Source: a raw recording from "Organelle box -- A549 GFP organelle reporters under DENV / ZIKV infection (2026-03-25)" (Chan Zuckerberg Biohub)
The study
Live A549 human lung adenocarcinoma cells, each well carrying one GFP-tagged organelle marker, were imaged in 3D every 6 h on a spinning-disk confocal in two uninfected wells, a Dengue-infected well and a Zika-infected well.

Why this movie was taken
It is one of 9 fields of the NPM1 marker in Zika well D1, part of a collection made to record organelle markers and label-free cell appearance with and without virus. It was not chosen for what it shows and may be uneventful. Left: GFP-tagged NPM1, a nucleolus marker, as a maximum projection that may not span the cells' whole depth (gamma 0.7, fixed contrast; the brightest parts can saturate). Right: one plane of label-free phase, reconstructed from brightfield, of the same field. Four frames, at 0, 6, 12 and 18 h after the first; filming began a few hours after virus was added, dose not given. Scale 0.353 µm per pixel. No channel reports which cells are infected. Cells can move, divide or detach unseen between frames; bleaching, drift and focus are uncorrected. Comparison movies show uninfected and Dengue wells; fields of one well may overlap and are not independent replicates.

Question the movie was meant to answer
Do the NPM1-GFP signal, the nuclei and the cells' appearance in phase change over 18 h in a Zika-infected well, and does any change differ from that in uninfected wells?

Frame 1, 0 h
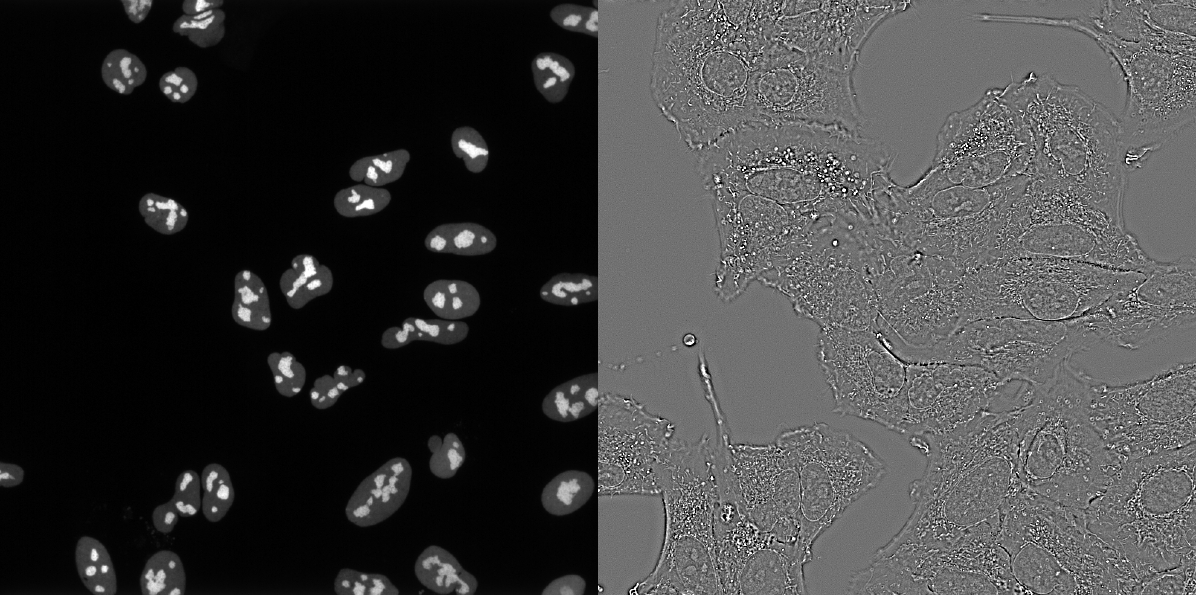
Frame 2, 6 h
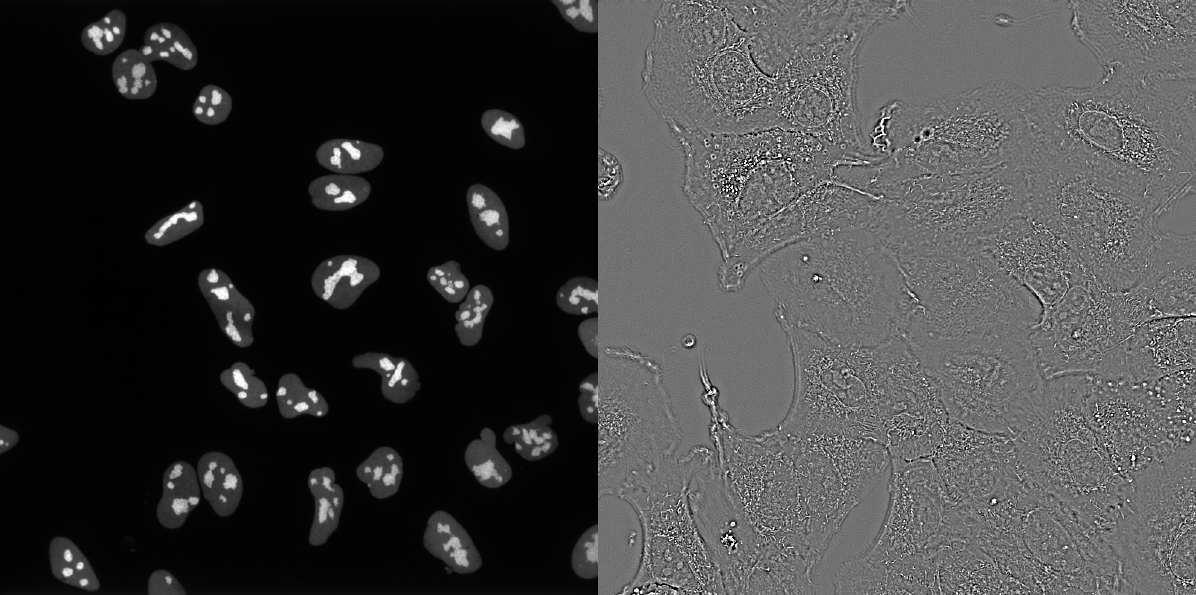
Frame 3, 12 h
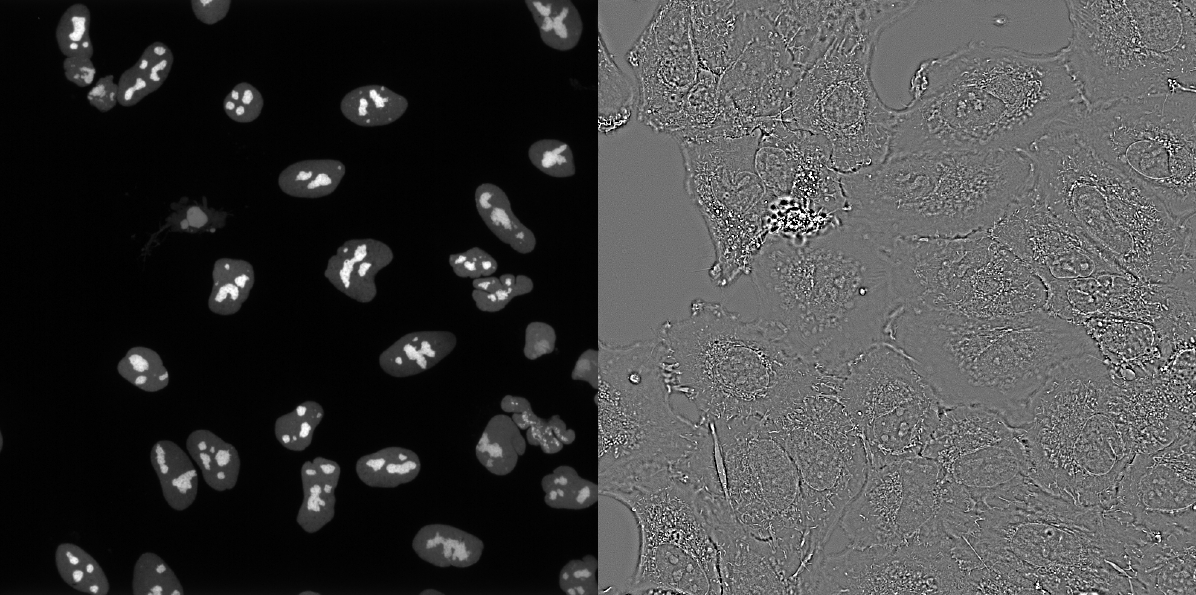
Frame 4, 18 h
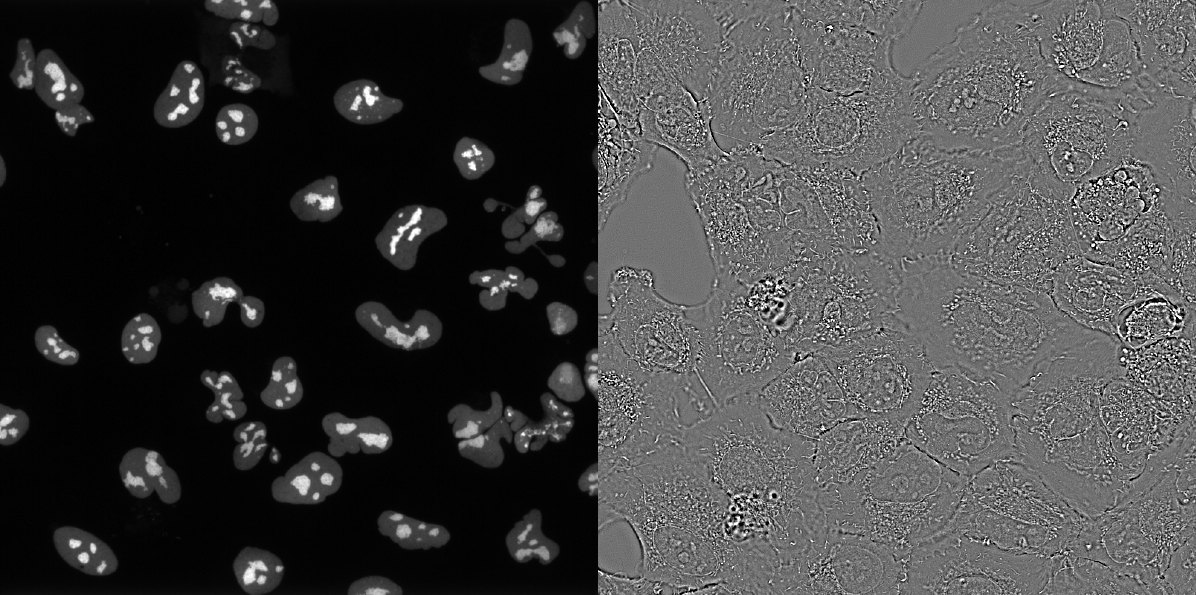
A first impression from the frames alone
Nucleus drawn into lobes and thread-linked bulbs inside a heavily vacuolated cell. Frames: two lobed bodies keep bright NPM1 and trail round bulbs on thin threads, while phase shows a rounded cell packed with large vesicles; the elongated nucleus there looked ordinary at 12 h. Known: Zika can cause massive ER-derived vacuolation and paraptosis-like death in other cells, in which nuclei need not fragment as in apoptosis. Inference: swelling vesicles may squeeze nuclear lobes into tethered bulbs. Chromatin bridges after faulty mitosis, or apoptosis, are alternatives. It is one cell.

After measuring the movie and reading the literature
Two lobed nuclear bodies trailing bulbs on threads
At one place in one of six fields viewed, in a Zika-treated well, where an ordinary elongated nucleus had lain there were six hours later two near-equal lobed nuclear bodies, each trailing a small ball on a thread; whether faulty division or pinching made them was not seen, and squeezing by swollen vesicles is not supported.

This is one site, in one frame of one of six fields, and the tests that would explain it cannot be run: there is no stack, DNA label, infection stain or finer time series.

The structure is real. At 18 h, near the right edge of the Zika field, two lobed bodies keep bright NPM1 cores, and each trails a small round bulb on a thin thread. The threads stand well above background and nothing in the object is saturated. Projection cannot invent these shapes, but it could fake a join, hide a bridge or overlay two cells.

At 6 and 12 h an ordinary elongated nucleus lay there, with linearised NPM1 of about 454. The 18 h complex totals 469-506 and separates into 241 and 212. Position and signal suggest succession, but neighbours cannot all be followed uniquely over 6 h, so this is inference.

The first reader proposed squeezing by vesicles. The overlay does not support it: the rounded coarse mass encloses only the upper body, while the lower body and its bulb lie outside its rim. In another Zika field the one cell found with far larger vacuoles keeps a fairly smooth nucleus, as does a rounded coarse neighbour, and petal-shaped nuclei occur in flat cells without obvious vacuoles. These are few cells and one phase plane.

Near-equal halves with nucleolar material in each favour an abnormal division (about 45%) over interphase pinching (30%). Against division: no spindle was seen, the threads do not join the bodies, the parent's signal was only the field median, and a conserved total fits pinching equally. No normal division was measured as a control.

No like pair of bulbs was seen in five other movies, but the thread search was tuned on the target and gave other, unlike hits. Low-solidity objects were commoner in Zika than uninfected fields at 18 h (23/69 against 5/41) and not at 0 h (8/47 against 5/27). The target is counted twice there, touching nuclei inflate both counts, one Zika field (3/18) matches uninfected (4/20), and there is one Zika well. This is a lead, not an effect of virus.

The record reports none of this. The nearest work opened is PMC5180086, aberrant mitoses and micronuclei in Zika-infected progenitors; stalked interphase buds without virus are known (PMC3206950). What remains new is only the form of one object of a known kind.

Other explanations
1. Interphase lobing or pinching of one nucleus by the cytoskeleton: about 30%. For: petal-shaped nuclei in flat cells without obvious vacuoles in main frames 3-4 and Zika field 7; conserved total. Against: near-complete split into near-equal halves within 6 h; no comparable long threads elsewhere. No cytoskeleton label, untested.
2. Squeezing by swelling vesicles (first reader): about 10%. For: the upper body does lie in a coarse vesicular mass, and one phase plane can miss vesicles above or below. Against: the lower body and bulb are outside that mass in this plane; 1 of 1 cell found with much larger vacuoles (Zika field 7 frame 4) has a fairly smooth nucleus; the one rounded coarse neighbour (561,317) has a smooth nucleus, solidity 0.97; lobed nuclei occur without vacuoles. These are few counter-examples.
3. Cell death with nuclear fragmentation: about 9%. For: rounding, coarse phase. Against: NPM1 stays in bright cores with the total conserved; two cells judged dying by eye were dim or diffuse (main frame 3 near (195,220); Dengue frame 4). No caspase label, untested.
4. Two overlapping or unrelated cells, or engulfment: about 6%. For: phase places the bodies differently; neighbours are not uniquely tracked. Against: the summed signal is close to that of the one previous nucleus.
5. Saturation or display artefact: negligible. Projection: shape survives, connections are not proven.

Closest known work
Nearest: PMC5180086 (opened at passages): live H2B imaging of Zika-infected human neural progenitors shows multipolar spindles, lagging chromosomes, micronuclei and progeny death more often than in mock. Same: virus, live nuclei, aberrant division leaving extra bodies. Differs: DNA label, 10-min frames, neural cells. Left as new: only the form, two lobed NPM1-positive bodies with thread-tethered bulbs, once, in an A549 Zika well.
PMC3206950 (opened at passages): interphase nuclear buds on thin chromatin stalks, coupled to cytoplasmic blebbing. Same: stalked-bulb form. Differs: no virus; lamin-negative buds in large blebs.
PMC5303270 (opened at passages): Zika, and similarly dengue, raise centriolar foci and can cause multipolar spindles in some cultured human cells. Differs: immunofluorescence, not A549.
PMC13672370 (opened at passages): nuclei after mitotic slippage are soft and deformed by microtubules. Same: lobed shapes. Differs: no virus; one polyploid nucleus.
PMC7508361 (opened at passages): Zika-infected myoblasts show vacuolization and 'nuclear alterations', called paraptosis-like. Differs: 48 h, electron microscopy; no tethered bulbs in the passages read.
PMC13288479 (opened at passages): Zika and West Nile replication vesicles cluster beside the nucleus in A549 within a microtubule cage. Differs: nuclear shape not measured in the passages read.
PMC10766649 (opened at passages): SUN2 links flavivirus NS1 with actin; nothing on nuclear shape in the passages read.

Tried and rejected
The first thread detector (threshold 22, larger opening) missed the target, so its nulls were discarded. A second version (threshold 14, radius 3) found the target; at 14 or 22 it also gave hits in Zika fields 7 and 4, both uninfected fields and Dengue, several at field edges and none a like long tether by eye. At threshold 22 it misses the target. Phase local-SD maps did not single out the vesicular cell from edges and debris. The solidity excess was not taken as a virus effect, for the reasons under novel_case. Vesicle squeezing was set aside on the overlay and a few counter-examples.

